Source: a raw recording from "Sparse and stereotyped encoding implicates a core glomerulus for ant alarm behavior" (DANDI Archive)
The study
The authors image odour-evoked calcium signals in the antennal lobe, the brain's first smell centre, of living clonal raider ants (Ooceraea biroi). They give alarm pheromones, general odorants or paraffin oil (negative control) to ask how alarm pheromones are represented across glomeruli and how alike this is between individuals.

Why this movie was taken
It is one of many recordings, not chosen for what it shows, from the unilateral alarm pheromone experiment. A worker 97-104 days into adulthood received 48% 6-methyl-5-hepten-2-one, an alarm pheromone, from 2.3 to 7.3 s. Olfactory sensory neurons express GCaMP6s (ObirOrco-QF2, 15xQUAS-GCaMP6s), which brightens as calcium rises. Right antennal lobe by two-photon; up lateral, right anterior, though the picture may be rotated or mirrored. Left panel: fluorescence, dim planes brightened. Right panel: rise over the first two volumes, black 0% or less to white +150%; falls are not shown. Both are maximum projections of 8 planes 15 µm apart (35-140 µm deep), so depth is lost. 40 volumes, about 1.2 s apart, 0-47.18 s; 0.385 µm per pixel. Sideways shifts were corrected; depth drift and bleaching were not. Movement can cause speckle, patches or bright edges at right.

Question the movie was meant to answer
Does calcium in the antennal lobe change around this odour, and if so where, when and for how long?

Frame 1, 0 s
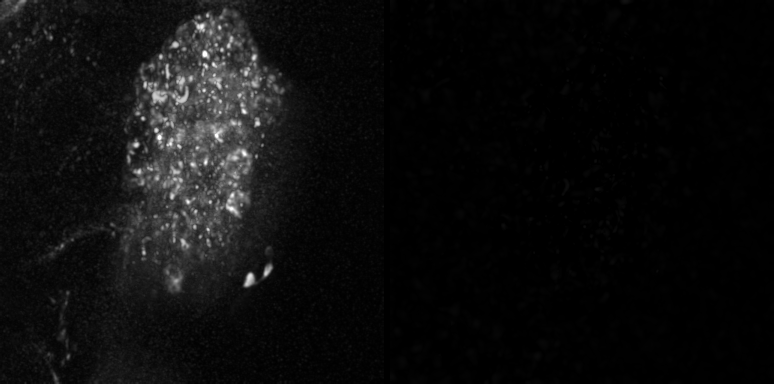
The antennal lobe fills the labelled region: a dense neuropil where axons of olfactory sensory neurons arrive from the antenna and end in glomeruli. In insects generally, neurons sharing a receptor converge on the same glomerulus, so odour identity becomes a pattern of active glomeruli; clonal raider ants have about 500. There, sensory terminals release transmitter onto projection neurons, which carry the signal to higher brain centres, while local interneurons adjust it. GCaMP6s is made only in the Orco-positive sensory neurons, so this recording reports calcium in the input axons, not the lobe's output.

At 2.3 s the antenna will meet 6-methyl-5-hepten-2-one. If receptors tuned to it fire their neurons, spikes should open calcium channels in the terminals and brighten particular glomeruli.

For now the lobe is in its pre-odour state. Sensory axons and terminals show resting GCaMP6s fluorescence as a diffuse haze with many bright specks and curls, probably varicosities or indicator-rich axon segments; their brightness reflects expression as well as calcium. The two very bright bodies just outside the lobe are of uncertain identity. The near-black rise map is expected, since this volume helps define the baseline, so it does not prove the neurons are silent.

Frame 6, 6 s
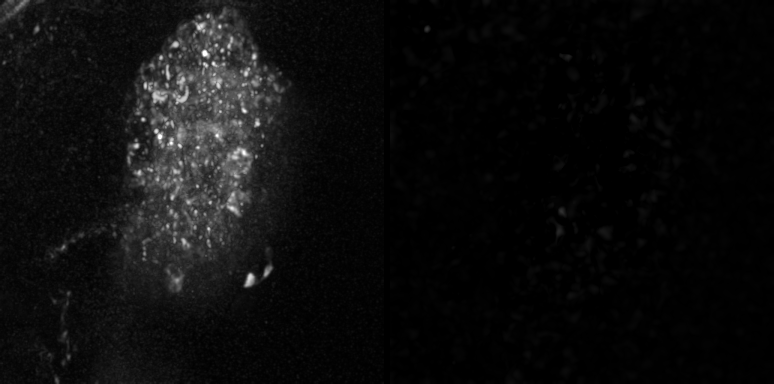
About 3.7 s into the nominal odour pulse, the sensory terminals of one glomerulus may be starting to respond. On the anterior side of mid-lobe, a ball of terminals already visible at rest brightens by roughly 8-9% over the two preceding volumes and stands out more from its neighbours. It is the largest glomerulus-sized brightening anywhere in the lobe, while the lobe as a whole dims slightly. The rise map barely shows it, because these terminals had first dimmed by bleaching or depth drift and are only now regaining their starting level. One volume is thin evidence, so this stays tentative. The other faint specks in the rise map change place between volumes and also occur outside the lobe, so small tissue movements or noise explain them better than firing.

GCaMP6s usually brightens within a second of strong firing, so a start this late suggests that odour reached the antenna late or drives its receptors weakly at first. In a companion study from the same laboratory, odour delivery had a built-in 3 s delay (PMC11265976); whether the listed onset already includes such a delay is unknown. Falls in calcium would go unseen in the rise map.

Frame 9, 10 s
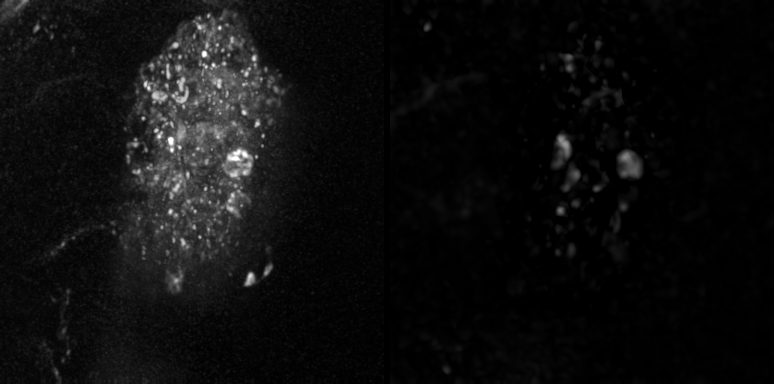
Olfactory sensory terminals now respond in a few glomeruli. The ball of terminals that had just begun to brighten at 6 s appears in the rise map at 7 s, near the nominal end of the pulse. It grows in place through 10 s into a compact patch about 12 µm across, probably one glomerulus, with a mean rise of about 34%. On the opposite side of mid-lobe a second, elongated patch first appears at 7 s and gains a neighbouring patch by 10 s, perhaps another glomerulus. Most of the lobe stays dark, so the detectable input is sparse, as expected if few receptor types bind this ketone; other alarm pheromones also activate only a few of this ant's glomeruli (PMC11265976).

The rise continuing past 7.3 s probably reflects late-arriving or lingering odour, plus slow GCaMP6s kinetics. The small scattered spots at 10 s are less certain: a fibre outside the lobe also brightens, suggesting a depth shift. That could also contribute to the main patches, though their sustained, glomerulus-sized growth favours calcium entry, and the compact glomerulus had brightened well before this shift.

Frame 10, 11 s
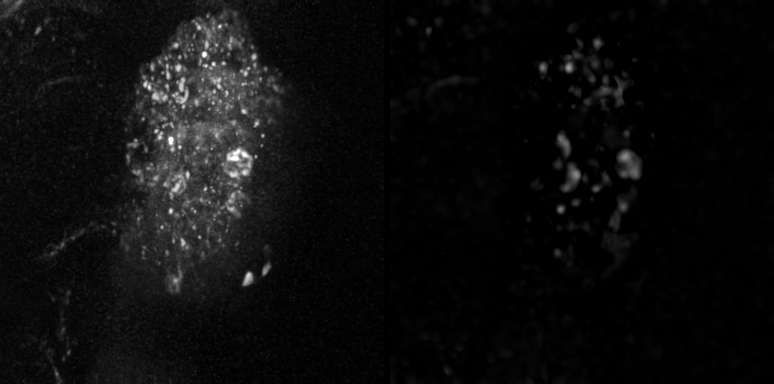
The responding sensory terminals stay bright almost 4 s after the nominal end of the odour, but they no longer change together. The compact glomerulus holds nearly the same rise, as if calcium entry and clearance were close to balance, or as if GCaMP6s were releasing calcium slowly. Across the lobe, the elongated patch shrinks and dims while its neighbour enlarges, and curled terminals now stand out there in the fluorescence. This supports two separate groups of terminals, probably two glomeruli, with different time courses.

A depth shift could produce the same exchange by carrying one patch out of the sampled planes and the other in. Tissue movement is likely contributing, since the fibre outside the lobe again changes its outline. Several small spots toward the lateral end of the lobe also strengthen, some in places already lit at 10 s; they could be single varicosities, but are too small and scattered to count as new glomerular responses.

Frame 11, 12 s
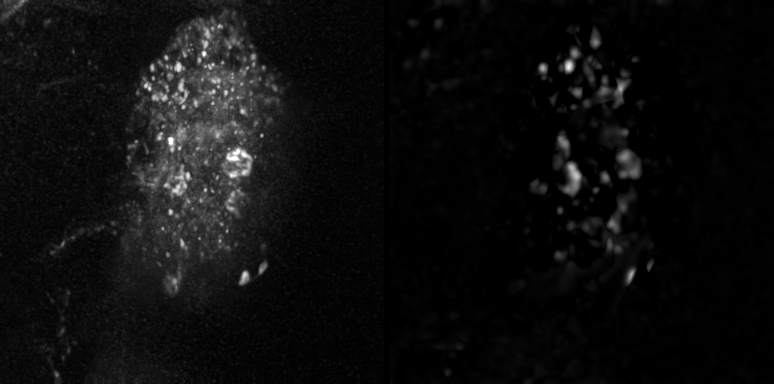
The strongest evidence for odour-evoked calcium still lies in the two main terminal groups, now nearly 5 s past the nominal end of the pulse. The compact glomerulus keeps its position, shape and rise, so its calcium is holding near the level reached at 10 s. Across the lobe, the curled terminals brighten further while the elongated patch beside them changes little. The curled group therefore still looks like a slower or later input, through lingering odour or slower calcium clearance, although depth drift could also bring more of it into the sampled planes.

Most of the newly lit spots do not establish that more glomeruli were recruited. The two bright bodies outside the lobe shift by about 2 µm and gain bright edges in the rise map, showing that the tissue moved, while many patches appear near them at the medial end. A faint, glomerulus-sized haze lateral to the compact glomerulus could be a weak new response, but needs to persist to be convincing.

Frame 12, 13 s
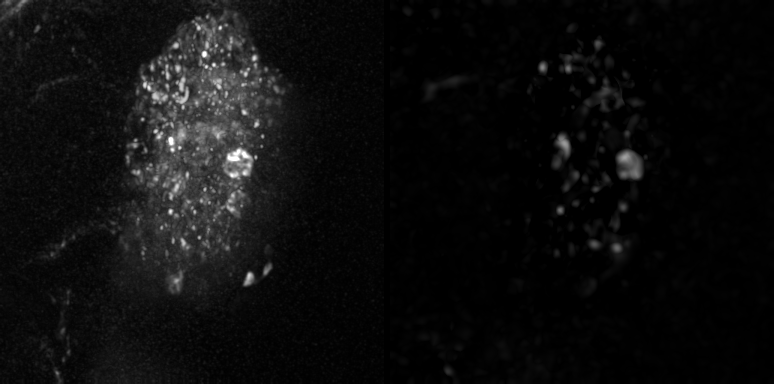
The compact glomerulus remains the most secure response: its sensory terminals carry still more calcium nearly 6 s after the nominal end of the odour. Its rise is about a third larger than at 12 s and fills the glomerulus more evenly. Lingering odour or continued firing could drive the increase, although part of it may come from the tissue settling back after the shift at 12 s. The elongated patch across the lobe also persists with little change.

The curled terminals beside it lose most of their rise within one volume, and their curls are no longer distinct in the fluorescence. Calcium clearance should dim terminals, but losing the structure as well suggests that they moved out of the sampled planes. The case for a separate, later input there is therefore weaker. The bright bodies outside the lobe shift back, and many scattered patches fade together, which also fits tissue movement. The haze lateral to the compact glomerulus fades with them, so it is not a convincing response.

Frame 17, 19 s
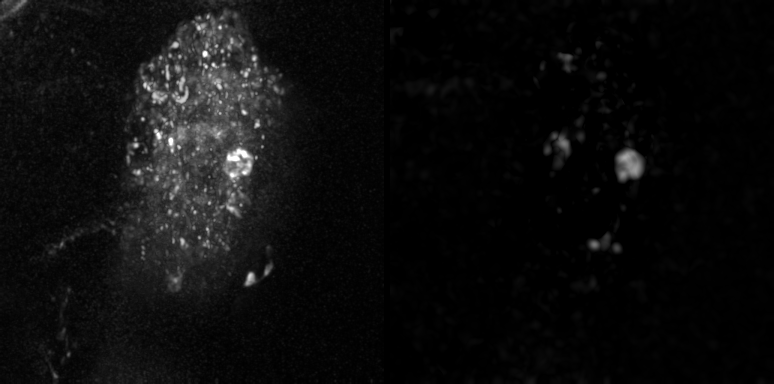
The sensory terminals of the compact glomerulus gain still more calcium, almost 12 s after the nominal end of the odour. The rise stays in place, is about a third larger than at 13 s and reaches a mean of roughly 60%. GCaMP6s normally loses most of its signal within a few seconds of firing ending, so slow indicator kinetics cannot explain a signal that is still growing. Odour lingering at the antenna or prolonged firing of these neurons is more likely; in fly larvae and flies, some odorants leave a receptor active for minutes after a brief pulse (PMC4735300). A lasting depth shift could add to the rise.

Across the lobe, the elongated patch persists more weakly and breaks into several pieces, as if only some terminals remain elevated or different ones are being sampled. A small patch beside it fades at 17 s, returns at 18 s and is gone by 19 s, when many scattered spots also drop together. Such flicker suggests tissue movement rather than calcium clearance. A small cluster at the medial end outlasts this drop, but whether it is a weak response remains uncertain.

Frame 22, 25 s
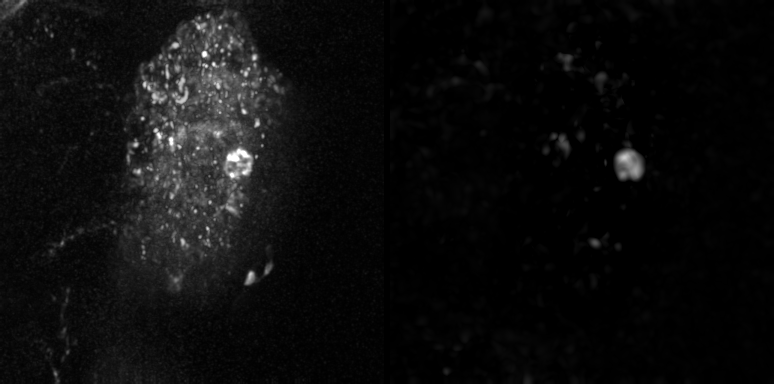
The compact glomerulus still receives strong sensory input almost 18 s after the nominal end of the odour: its terminals hold their calcium rise with no sign of decay, and bleaching would only have lowered it. It also stays steady at 22-23 s, when scattered spots and a short curved patch light up across the lobe and then fade by 24 s. That brief speckle fits tissue movement, and the glomerulus's indifference to it strengthens the case for sustained calcium, although a slow, lasting depth drift is not excluded.

Across the lobe, the elongated patch stays in place but weakens, leaving fainter fragments by 25 s. If both are true responses, the two inputs are now separating: a falling trace of ketone might still drive a sensitive receptor while dropping below the threshold of a less sensitive one. Drift could produce the same loss. The small medial cluster also fades, so it remains a doubtful response.

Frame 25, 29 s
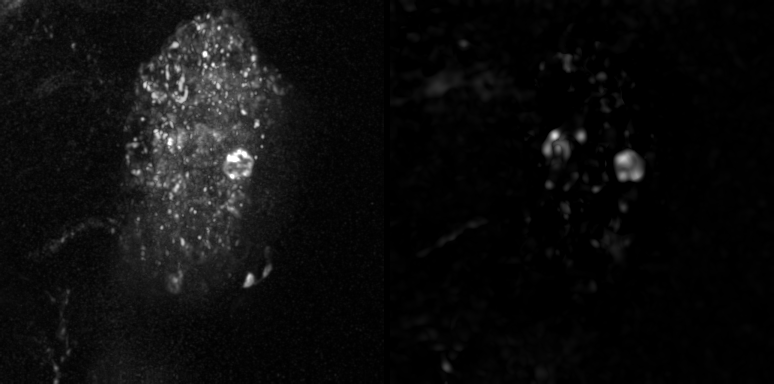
The compact glomerulus still holds most of its raised calcium about 22 s after the nominal end of the odour, but it has begun to lose some: its rise slips volume by volume from 25 s and is about a seventh smaller by 29 s, with the same shape. Sensory neurons that are still firing, probably driven by lingering ketone, remain the best explanation for so slow a fall.

Across the lobe, the elongated patch fades slightly at 27 s, then strengthens sharply at 28-29 s into a horseshoe of terminals, while the small patch beside it also brightens. No second odour pulse is listed, so renewed firing would have to be spontaneous or follow a fluctuation in residual odour. Tissue movement is more likely: by 29 s a fibre and hazy tissue outside the lobe light up too, with many scattered spots, and the resting varicosities change their appearance. A depth shift could bring these terminals back into the sampled planes, where they may still carry raised calcium. My suggestion at 25 s that the two inputs were separating is therefore weaker, since the earlier fading may also have been movement.

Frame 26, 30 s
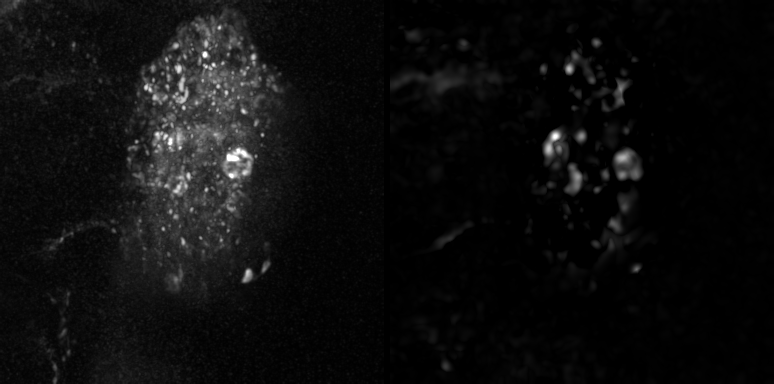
The sampled tissue shifts in this volume, so most of the newly bright neuropil is poor evidence for new sensory input, more than 22 s after the nominal end of the odour. The bright bodies outside the lobe move about 2 µm laterally, resting varicosities change their appearance, and irregular patches appear together near the lateral end and along the anterior side, medial to the compact glomerulus.

The compact glomerulus loses about a fifth of its rise as the tissue moves. This continues the slow fall seen since 25 s but is steeper, so one volume cannot separate clearing calcium from altered sampling. In the posterior horseshoe, one limb brightens while the other weakens, which fits resampling of its terminals better than a uniform burst of firing. Just medial to it, a curved patch appears where curled terminals now stand out in the fluorescence. These may be the curled terminals lost at 13 s, returned to the sampled planes; whether they still carry raised calcium is uncertain.

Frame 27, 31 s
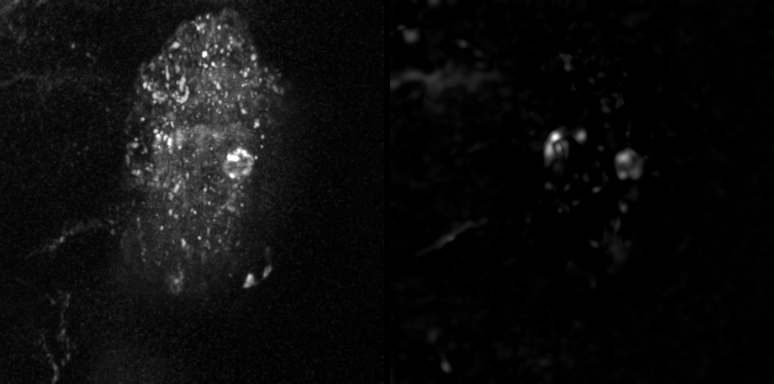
Most of the apparent activity at 30 s vanishes within one volume, nearly 24 s after the nominal end of the odour, but the compact glomerulus does not recover with it. The bright bodies outside the lobe move back medially by about 2 µm as the irregular patches along the anterior side and near the lateral end fade together, which supports a brief tissue shift over a burst of input. The curved patch medial to the horseshoe also disappears, and its curled terminals are again indistinct in the fluorescence, as at 13 s, so they probably left the sampled planes again.

The sensory terminals of the compact glomerulus keep their shape but lose another fifth of their rise, which is now almost 40% smaller than at 29 s. Because the brief shift has reversed, calcium may really be falling here as drive to these neurons weakens. The posterior horseshoe and the small patch beside it stay bright, so they do not depend on that brief shift and the two main groups no longer change together. The fibre and haze outside the lobe remain lit too, however, so a longer-lasting depth shift could still account for either change.

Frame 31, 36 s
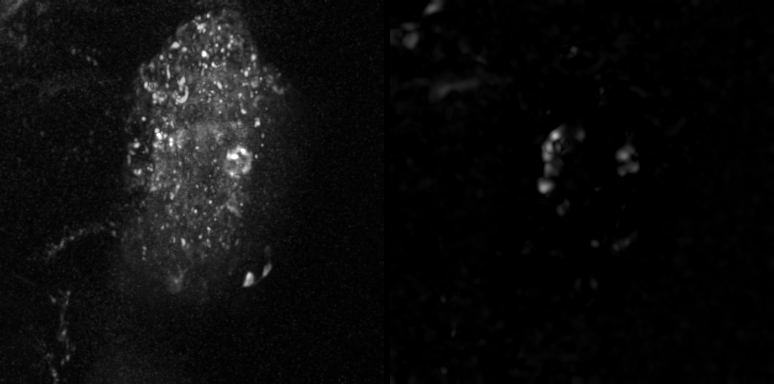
The sensory terminals of the compact glomerulus hold a reduced but steady calcium rise until 35 s, nearly 28 s after the nominal end of the odour, then lose about half of it within one volume. By 36 s the rise has broken into separate pieces and the glomerulus looks dimmer and hollower in the fluorescence. Calcium clearance after firing stops should dim the terminals more evenly, so such a patchy drop suggests that different terminals are being sampled. A further real decline could be starting, but it needs to continue in later volumes.

Across the lobe, the posterior horseshoe extends medially from 33-34 s as a chain of patches, and the one at its medial end brightens through 35 s and persists at 36 s. These could be terminals of a neighbouring glomerulus, but a new input so long after the pulse would be surprising. The fibre outside the lobe loses its rise at 36 s while other tissue there brightens, so a depth shift more simply explains a sudden loss in the compact glomerulus while the posterior chain holds.

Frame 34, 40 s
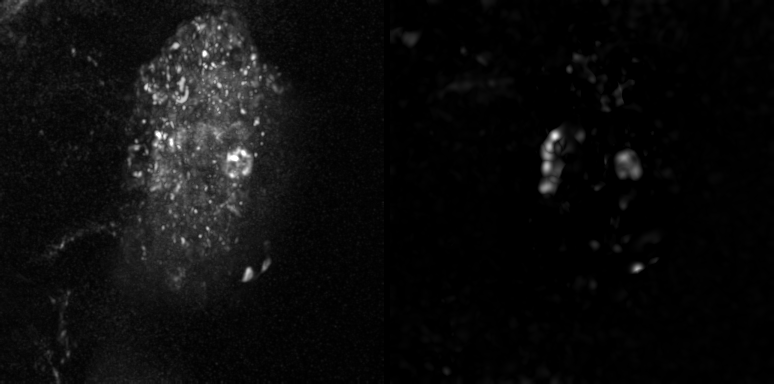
The sensory terminals of the compact glomerulus regain their calcium signal by 38 s and hold it through 40 s, about 33 s after the nominal end of the odour. The separate pieces seen at 36 s fill back into one ball of the same size and position, so that drop was not the start of a real decline; different terminals were probably sampled for one volume. Lingering ketone or self-sustained firing could keep calcium high, but a lasting depth offset could also add to the rise.

The posterior horseshoe and its chain of patches also persist, slightly brighter by 40 s, while the hazy tissue outside the lobe fades. Their rise is therefore not simply tied to that tissue's shift, which modestly favours raised calcium there. The faint patch just medial to the chain nearly disappears, so it does not support a newly recruited glomerulus. At 40 s, spots scatter through the anterolateral lobe as one bright body outside it gains a bright edge, which suggests movement.

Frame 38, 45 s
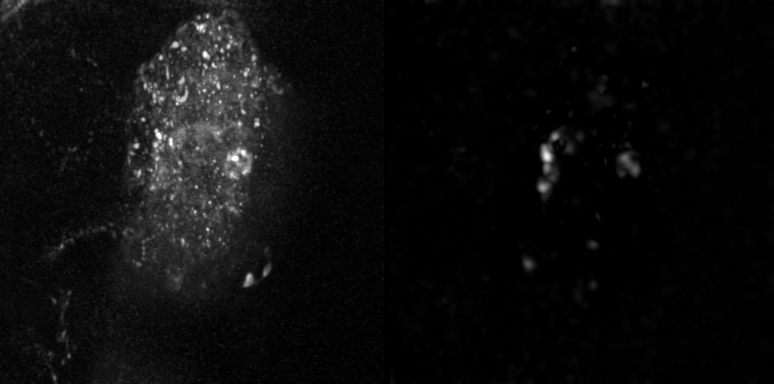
The sensory terminals of the compact glomerulus are now losing calcium steadily. Their rise falls in every volume after 41 s and is about 40% smaller by 45 s, almost 38 s after the nominal end of the odour, when it also looks patchier. A gradual fall over several volumes, while the bright bodies outside the lobe stay still, fits weakening drive and calcium clearance better than a brief tissue shift, though slow depth drift could contribute. Neither main group has returned to baseline.

In the posterior group, the lateral end of the horseshoe weakens while the terminals just medial to it brighten, and a ring of resting varicosities beside them changes shape. That exchange fits a shift in sampling better than calcium clearance. The anterolateral spots seen at 40 s fade by 41 s along with the bright body's edge, supporting movement as their cause. A small spot at the posteromedial margin appears at 41 s and strengthens through 45 s. Its persistence is unlike flicker, but it is smaller than the compact glomerulus and starts more than 30 s after the pulse, so slow drift or spontaneous activity is likelier than a direct odour response.

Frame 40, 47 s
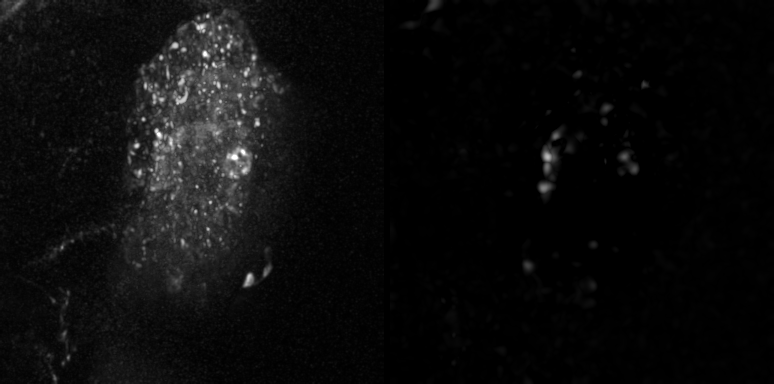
Calcium keeps falling in the sensory terminals of the compact glomerulus as the recording ends, nearly 40 s after the nominal end of the odour. The glomerulus dims at 46 s and splits into three pieces by 47 s, leaving a mean rise of about 12%, roughly a fifth of its largest value, though it still stands out from its neighbours more than before the odour. The break-up at 36 s reversed in one volume, whereas this fall has run through every volume since 41 s, so clearing calcium is the likelier cause. The posterior chain does not share it: it holds through 46 s and then loses about a third at 47 s. Tissue outside the lobe, at the posterolateral corner, lights up at 47 s, so a tissue shift probably adds to this last step in both groups. The posteromedial spot persists but weakens slightly.

Overall, the movie supports a sparse rise in sensory input that begins at about 6-7 s and is most convincing in the compact glomerulus, where calcium climbs until about 21 s and then declines. Its long duration probably reflects lingering ketone or continued firing; one trial without its oil control cannot say which, or exclude a contribution from depth drift.

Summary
Olfactory sensory neurons carry odour information from the antenna into glomeruli, where their terminals signal to projection neurons. GCaMP6s reports calcium in these input terminals only. A compact ball about 12 µm across on the anterior side, probably one glomerulus, starts to brighten at about 6 s, late in the nominal pulse. Elongated patches on the posterior side follow at 7 s. Most of the lobe shows no lasting rise, as expected if few receptor types bind this ketone. The compact glomerulus keeps gaining calcium long after the pulse: its mean rise is about 34% at 10 s and peaks near 67% at 21 s. It slips from 25 s, is back near 34% by 31 s, dips for one volume at 36 s, and falls steadily from 41 s to about 12% at 47 s. The posterior group weakens by 27 s, strengthens sharply at 28-29 s, later extends medially and is largest around 41 s. Tissue movement, clearest at 12, 30 and 40 s, explains many brief spots and probably some of the posterior changes. Lingering ketone or continued firing could sustain the compact response.

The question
The movie answers this partly. Calcium rises around this odour in one compact anterior glomerulus, from about 6 s to the end at 47 s; the frames from 19 to 25 s show it best. At 25 s it stands almost alone while most movement-related spots are absent, which makes it the most secure response. Other recordings support it: in a second 48% trial of this ant the same glomerulus brightens from 7-8 s and stays raised to the end, and in another ant, whose tissue hardly moved, a similarly placed glomerulus does the same. Depth drift is therefore unlikely to be the main cause. The posterior patches (12, 36 and 47 s) may be one or more further glomeruli, but their timing is confounded by tissue shifts. The scattered spots at 12 s are not good evidence. Falls are hidden, and no oil control was available for comparison, so this odour is the probable cause but not a proven one.

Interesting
1. The compact glomerulus goes on gaining calcium for about 13 s after a 5 s pulse and stays elevated for about 40 s. Its sensory neurons may keep firing, as fly neurons do for minutes after some brief odours (PMC4735300), or ketone may linger at the antenna. I am confident of the persistence, unsure of its cause. Measuring odour with a photoionisation detector, recording antennal spikes and imaging with a calcium-independent marker would separate these from drift.

2. Sensory terminals begin brightening almost 4 s after nominal odour onset. This could be delivery delay, or slow accumulation at weakly sensitive receptors. A similar or slightly longer lag in the other recordings, and a built-in 3 s delay in a companion study (PMC11265976), favour delivery. I am fairly sure of the lag. Faster imaging, a measured odour onset and a concentration series would test it.

3. Terminals within the compact glomerulus brighten unevenly, most strongly along the lateral rim around a dimmer interior, from 8 s onward. Sensory axons may occupy its outer part, or subsets may carry different calcium levels. I am moderately sure of the pattern, since the similar glomerulus in the other ant also has a bright rim, but not of its cause. Finer depth steps with a structural marker, plus labelling projection neurons, would test it.

